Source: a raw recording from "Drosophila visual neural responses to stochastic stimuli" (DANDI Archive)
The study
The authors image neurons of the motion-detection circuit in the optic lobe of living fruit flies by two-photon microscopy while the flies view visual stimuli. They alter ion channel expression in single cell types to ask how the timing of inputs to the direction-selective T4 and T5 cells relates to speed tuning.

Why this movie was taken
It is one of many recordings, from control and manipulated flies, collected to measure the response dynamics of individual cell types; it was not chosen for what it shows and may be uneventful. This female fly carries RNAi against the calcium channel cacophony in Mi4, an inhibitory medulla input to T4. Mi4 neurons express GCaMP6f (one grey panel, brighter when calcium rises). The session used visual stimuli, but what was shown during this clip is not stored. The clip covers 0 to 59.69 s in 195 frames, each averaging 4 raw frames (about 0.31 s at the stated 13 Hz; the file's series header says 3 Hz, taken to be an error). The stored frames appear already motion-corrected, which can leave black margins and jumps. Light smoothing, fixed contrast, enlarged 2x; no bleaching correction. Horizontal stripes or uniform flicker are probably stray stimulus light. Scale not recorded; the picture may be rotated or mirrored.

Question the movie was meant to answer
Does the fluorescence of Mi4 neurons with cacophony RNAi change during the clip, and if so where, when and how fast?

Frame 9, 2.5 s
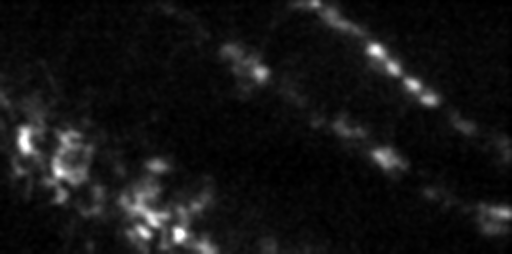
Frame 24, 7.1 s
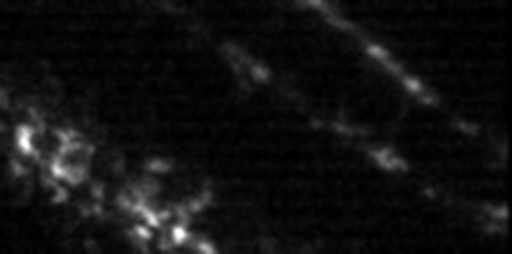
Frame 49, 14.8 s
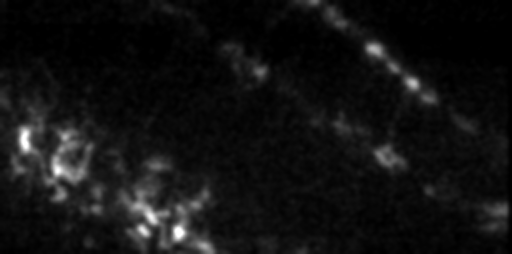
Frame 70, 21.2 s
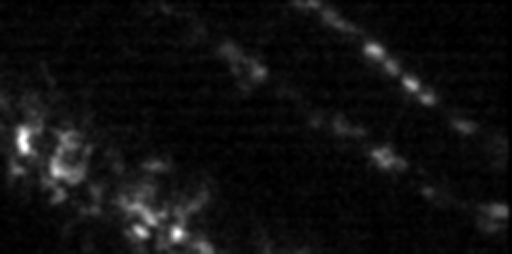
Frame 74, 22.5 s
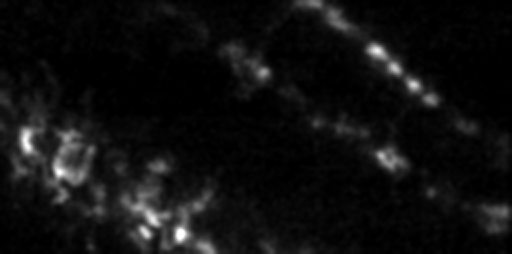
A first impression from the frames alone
Mi4 fluorescence rises repeatedly when the stray light changes from steady to fluctuating. Seen: stripes vanish about every 10.15 s (near 1.5, 11.4, 21.8, 32.0, 42.2 and 52.0 s). Within about a second the second swelling and the arbor beyond the fifth brighten in all six cycles, and the first swelling in five. My earlier measurement found the mean background unchanged across the switch, with only its fluctuation increasing. Known: Mi4 is described as a slow, sustained ON cell. Inference: a raised average under fluctuating light at constant mean would mean the cell rectifies or is contrast sensitive, and that evoked calcium survives cacophony RNAi. Stimulus-locked depth change is not excluded.

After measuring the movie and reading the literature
Fly Mi4 neurons brighten while stimulus light fluctuates
In one fly whose Mi4 visual neurons carry RNAi against a calcium channel, 26 of 29 measured spots glowed brighter (about 12% on average) in spells when stray stimulus light fluctuated around an almost unchanged average, but only two of five other flies showed a rise, one of them weakly.

Mi4 cells inhibit T4, and in this fly they carry RNAi against a presynaptic calcium channel. The first reader saw them brighten whenever stray stimulus light changed from steady stripes to fluctuation. The observation holds; the cause is untested, because stimulus logs and a calcium-insensitive marker do not exist for this clip.

The stripes come and go every 10.17 s. Dark-area background is nearly equal in the two states (97.7 vs 98.7 units) while its spread triples. Spots chosen only by brightness rise 11.5% on average in the stripe-free state, in six of six cycles; 26 of 29 rise. No off-period square wave reaches this size, and the onset step beats random onsets (p=0.0006, five onsets). The second swelling and the far parallel-row arbor rise in six of six cycles, the first swelling in five. Beads start within about half a second, peak near two seconds and sag. Unprocessed traces give +10.5% and the stillest frames +11.9%. Averaging four raw frames could not create a 10 s cycle; a stimulus-locked error in the archive's motion correction, or a slow depth change, is not excluded.

Some results go against the reading. Of five other movies, all with the same light alternation, one RNAi movie rises strongly (6/6 cycles), one control weakly (6/6, onset p=0.13), one control reverses, and two show nothing reliable. Two spots here, and five in the other RNAi movie, fall in every cycle, but surrogates give that often. The same surrogates, which keep the 10 s rhythm, also match the number of always-rising spots 19% of the time, so that count is not independent evidence. Patterns of variation already present in steady light span about 72% of the change map.

Best reading (about 75%, for two of three RNAi movies): stimulus-evoked calcium, with a nonlinearity somewhere between light and GCaMP turning fluctuation into a raised mean. 'Rectifying ON cell' is not shown. Indicator nonlinearity would do the same, true screen luminance is unknown, and in this fly the quick fluorescence changes run opposite to stray light 0.3-0.6 s earlier, whereas two controls run in the same direction.

The source paper could not be opened; the record's abstract does not report this. The nearest paper opened finds Mi4 voltage positively correlated with luminance under white noise (PMC8891015); what remains new is the raised mean calcium across the switch in flies carrying the RNAi. That is an expected kind of result for a rectifying path, such as the voltage-to-calcium step described for T5 (PMC8371135), so interest is modest.

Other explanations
1. Stimulus-locked depth shift or brain movement (about 15%). For: no red marker; some spots fall; steady-state patterns span most of the change map. Against: in-plane shift differs by 0.14 px or less between states; pattern correlation 0.9855 vs 0.9838; still frames keep the effect; rising and falling spots co-vary positively within states in the main movie (+0.78, +0.37), though not in rec_15983385 (-0.28, +0.08). Slow depth shifts are not excluded.

2. Stray-light leakage (about 2%): background differs by about 1 raw unit; bead rises are hundreds.

3. A small true difference in mean screen luminance, missed by the detector (about 10%, overlapping the main reading). Not testable here.

4. A slow rhythm or behavioural state aligned by chance (about 5%). Against: random-onset p=0.0006 and off-period test. For: with the 10 s rhythm preserved, surrogates often match the number of consistent spots. Transients in rec_15982323 and rec_15982666 may be of this sort.

5. GCaMP6f nonlinearity alone; compatible with everything seen.

6. Processing of the clip: averaging 4 raw frames blurs times by 0.31 s and smears motion, but a blur term adds almost nothing beyond gain (R2 0.66 to 0.67) and averaging cannot make a 10 s cycle. The archive's own motion correction was not inspected; an error locked to the stimulus is not excluded. The excerpt is 780 of 11577 raw frames, so six cycles only.

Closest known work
Nearest opened: PMC8891015 (Mi4 passages). Mi4 membrane potential is positively correlated with luminance under 60 Hz binary white noise. Same cell type and noise-type stimulus; differs in using voltage, no cacophony RNAi, and no steady-to-noise comparison in the passages read. Left as new: only the raised mean calcium across the switch, in 2 of 3 RNAi movies. The main movie's negative luminance relation does not match it.

PMC8371135 (passages): rectifying voltage-to-calcium step in T5; notes a model needing a linear Mi4. Same mechanism class, no Mi4 calcium in the passages read.

PMC13211874 (passages): L5 as main input to Mi4; measures Mi1 and T4/T5.

PMC11450186 (opened): luminance gain control; no Mi4 passage found.

PMC7003801 (not in the collection): lead on temporal contrast adaptation recalled from memory, untested. Ten searches gave nothing closer.

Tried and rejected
Stray-light leakage: rejected (background change about 1%). In-plane motion: rejected (shift R2 0.00; still frames +0.119; covariates leave 0.097). Blur: R2 0.18 alone, almost nothing beyond gain. Dark clipping: checked by upper quantiles. Registration, background subtraction and detrending as the cause: rejected (raw +0.105). RNAi-versus-control difference: not claimed; results are mixed in both groups, planes differ and two controls are dim. Sign reversal of the luminance response under RNAi: not claimed; one RNAi fly negative, two near zero or positive at short lag. Falling arbors as a real second class: not supported (surrogate p 0.70 main, 0.53 rec_15983385). Repeated noise sequences: not clearly seen.

